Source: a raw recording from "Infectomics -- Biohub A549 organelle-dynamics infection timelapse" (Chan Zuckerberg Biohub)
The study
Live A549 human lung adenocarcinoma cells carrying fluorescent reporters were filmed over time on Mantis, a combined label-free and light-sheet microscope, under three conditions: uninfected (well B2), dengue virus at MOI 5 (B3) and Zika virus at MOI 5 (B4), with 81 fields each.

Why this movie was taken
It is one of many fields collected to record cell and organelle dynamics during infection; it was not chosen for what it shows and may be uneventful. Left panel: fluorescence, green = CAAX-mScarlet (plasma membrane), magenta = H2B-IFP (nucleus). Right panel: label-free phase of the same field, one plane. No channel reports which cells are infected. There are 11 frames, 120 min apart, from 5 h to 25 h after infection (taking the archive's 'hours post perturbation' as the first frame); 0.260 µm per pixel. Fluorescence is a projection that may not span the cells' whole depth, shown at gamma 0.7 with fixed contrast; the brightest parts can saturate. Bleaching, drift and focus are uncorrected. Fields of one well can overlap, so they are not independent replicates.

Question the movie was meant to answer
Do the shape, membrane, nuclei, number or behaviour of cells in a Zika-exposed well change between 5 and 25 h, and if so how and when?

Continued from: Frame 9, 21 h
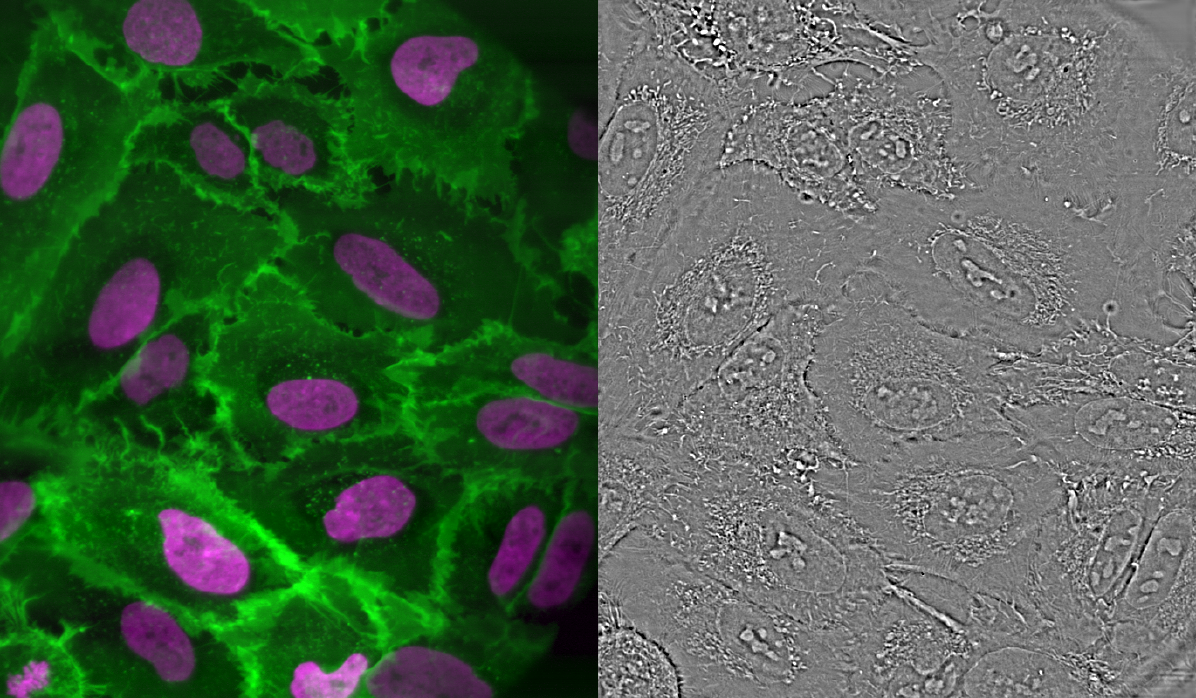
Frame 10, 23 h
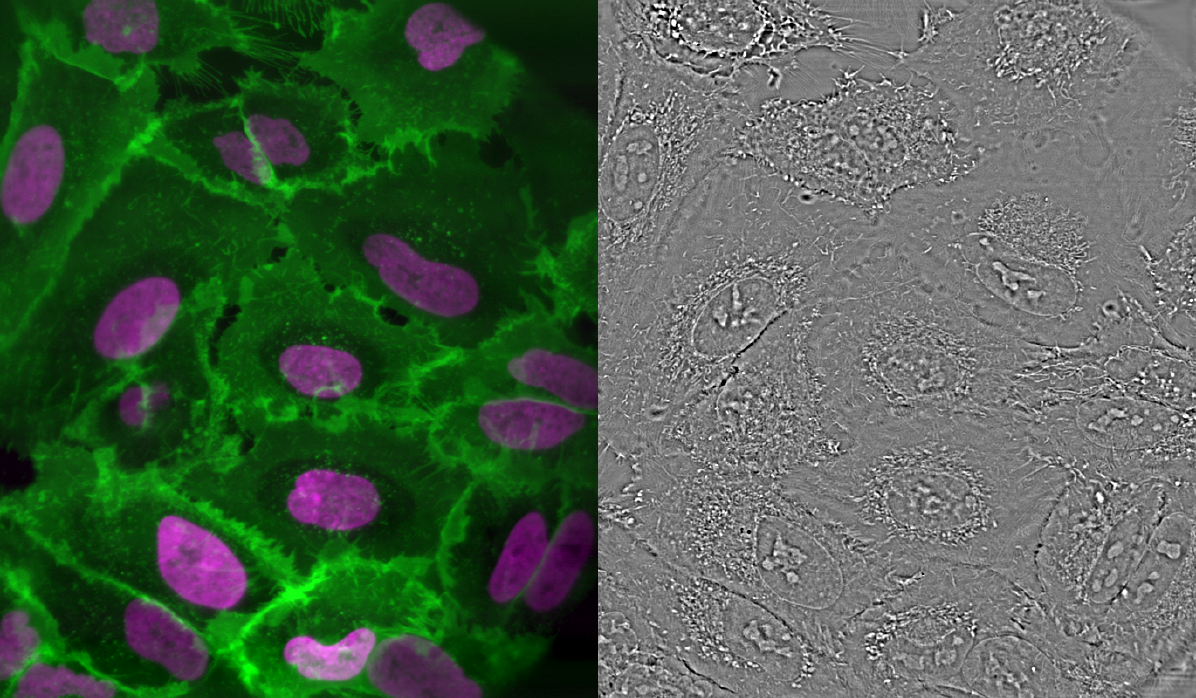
The lower-left cell has completed mitosis. Its rounded body and condensed chromosomes are gone, and two decondensed nuclei with scalloped outlines, typical of newly reassembled nuclei, lie close together there in flattened cytoplasm. Both are cropped, so a neighbour moving in is not fully excluded.

The upper daughters stay joined. Their nuclei now abut, with a thin CAAX-rich line between them that is also visible in phase, so a membrane separates them and this is not one binucleate cell. A similar CAAX line crosses the lower compact cell's nucleus, whose visible H2B has shrunk to one dim body with a blurred extension. Recent division is possible, but the cell is spread and an overlapping lamella hid this nucleus before, so I would not call it yet.

At the top, neighbours have pulled apart, leaving a gap spanned by thin, taut fibres, probably retraction fibres. The bright lobed nucleus at the bottom is now crescent-shaped, with nucleoli in a spread cell, so it is in interphase. In the central cell, granules cluster above a slightly concave nuclear side; this pattern reversed earlier, so it remains weak evidence for Zika replication.

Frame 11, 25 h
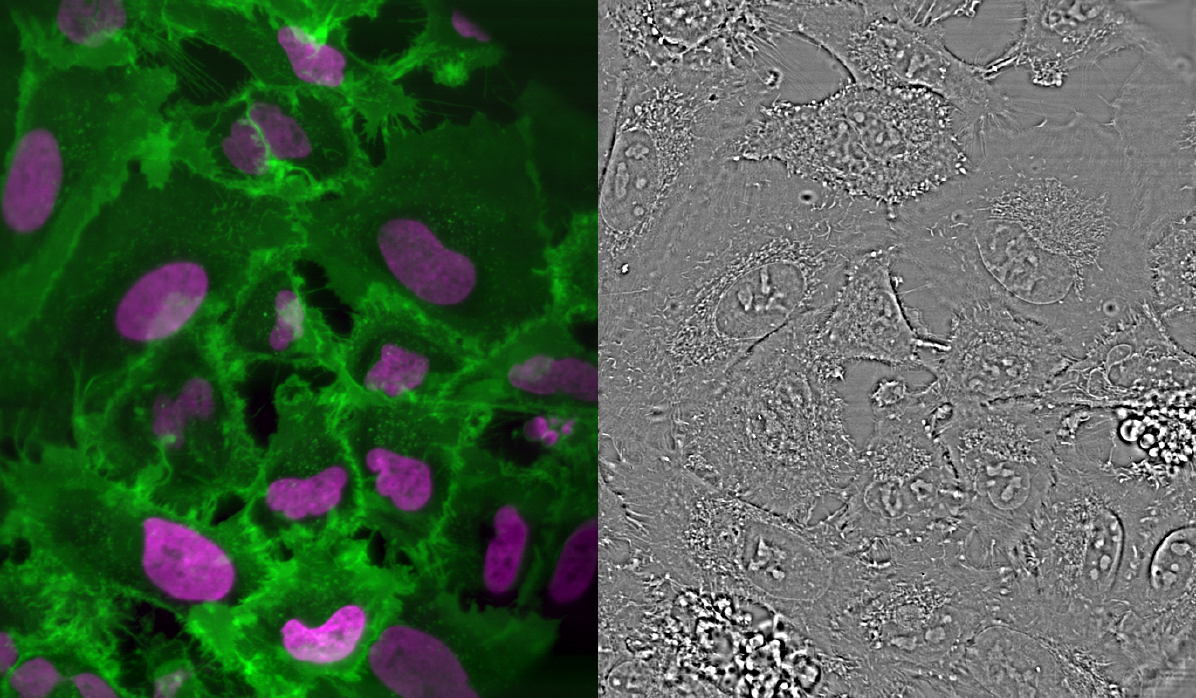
At least one cell has very probably died while others divide. At the right edge, a cell that held a smooth nucleus at 23 h has become a cluster of refractile blebs, the largest containing smooth, unequal H2B beads, as expected of apoptosis. A second blebbed mass at lower left lies where an interphase nucleus sat at 23 h; that nucleus is gone, only a small irregular H2B body remains, and its footprint is bare and crossed by CAAX-positive strands. Its cell has therefore retracted, but death is not certain: in an uninfected field a strongly blebbing cell pair with small H2B bodies had respread as daughters two hours later.

Below the central cell, two large cells have divided since 23 h. The lower one's nucleus is replaced by two lobed nuclei in adjoining cells. The upper one's is replaced by a nucleus on each side of a new gap; they differ in size, but their H2B brightness matches and sums to about nine tenths of the mother's. The top cell may also have divided.

The lower compact cell has one dim, lobed nucleus, which does not support division. The central cell's granules still sit against a notched nucleus. Zika can cause apoptosis, but infection at low dose did not reduce the confluence of wild-type A549 sheets over six days (PMC7349056), and no marker shows whether these cells were infected.

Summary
These A549 cells form a loose, motile sheet: they close gaps with CAAX-rich lamellae, reopen them as neighbours pull apart, and overlap one another. Bare substrate fell from about 13% of the imaged area at 5 h to 3% at 15 h, when the large upper gap had sealed, and stayed near 1–4% afterwards. Nuclei bent, notched and smoothed again, probably under cytoskeletal tension and crowding.

Divisions became visible later. A lower-right cell had condensed, prophase-like chromatin at 15 h and was two by 17 h. The upper compact cell was two telophase cells at 19 h, whose nuclei then enlarged; a small H2B speck beside one was probably a lagging chromosome. A rounded lower-left cell with visible chromosome arms at 21 h was replaced by two decondensed nuclei at 23 h. Two large central cells had divided by 25 h, and the top cell may have.

At 25 h a right-edge cell had blebbed and its H2B had broken into smooth beads, as expected of apoptosis. At lower left another cell had retracted into a blebbed mass and its nucleus was lost, so it may also have died. Zika entry, replication and release were not visible.

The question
Partly. Cells in this Zika-exposed well changed shape, contacts and position throughout, but no membrane or nuclear shape change was sustained across the field. H2B and CAAX dimmed over time; H2B also dims in uninfected fields, so this is probably imaging. Mitosis began by 15 h and continued to 25 h; probable death appeared only at 25 h. Nuclear number rose little, if at all; divisions, edge crossings and overlap make net growth uncertain.

The movie does not show whether Zika caused any of this. Three uninfected fields also show migration, gap closure and division, so those behaviours do not mark infection. Another field of the Zika well shows large, phase-lucent vacuoles around the nuclei of a few cells at about 19–25 h, not evident in the uninfected fields viewed or clearly here. Zika is reported to cause ER-derived vacuoles and a paraptosis-like death (PMC6971992), so that is a better candidate infection effect than anything in this field. Early widespread killing is not seen; later killing remains possible.

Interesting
1. The central cell's granules gathered against a flattened nucleus at 13 h, dispersed, then fanned from a notched side at 23–25 h. This could be centrosome and Golgi repositioning or, less securely, a Zika replication compartment; in astrocytoma cells these distort the nucleus and were present in 23% of infected cells at 12 h and 79% at 24 h (PMC8699624). The late episode therefore fits better than the early one. Confidence in the pattern is moderate, in a viral cause low. Stain for dsRNA, NS3 or NS4B, ER, Golgi and centrosome, and compare uninfected wells.

2. The upper cell's division left a separate H2B speck at 19 and 21 h, probably a lagging chromosome forming a micronucleus. Ordinary instability of this cancer line could explain it; a viral effect on mitosis is only a guess. Confidence that it is chromatin is moderate, in the cause low. Image faster in three dimensions with kinetochore and tubulin markers, and count such errors in all three wells.

3. The top cell's perinuclear vesicles became much coarser and more refractile from 13 to 19 h. They may be lipid droplets, lysosomes or early vacuoles. Similarly granular uninfected cells exist, so confidence in the change is high and in a viral cause low. Add lipid, lysosome and ER markers with an infection stain, and score vesicles and lucent vacuoles across all fields.

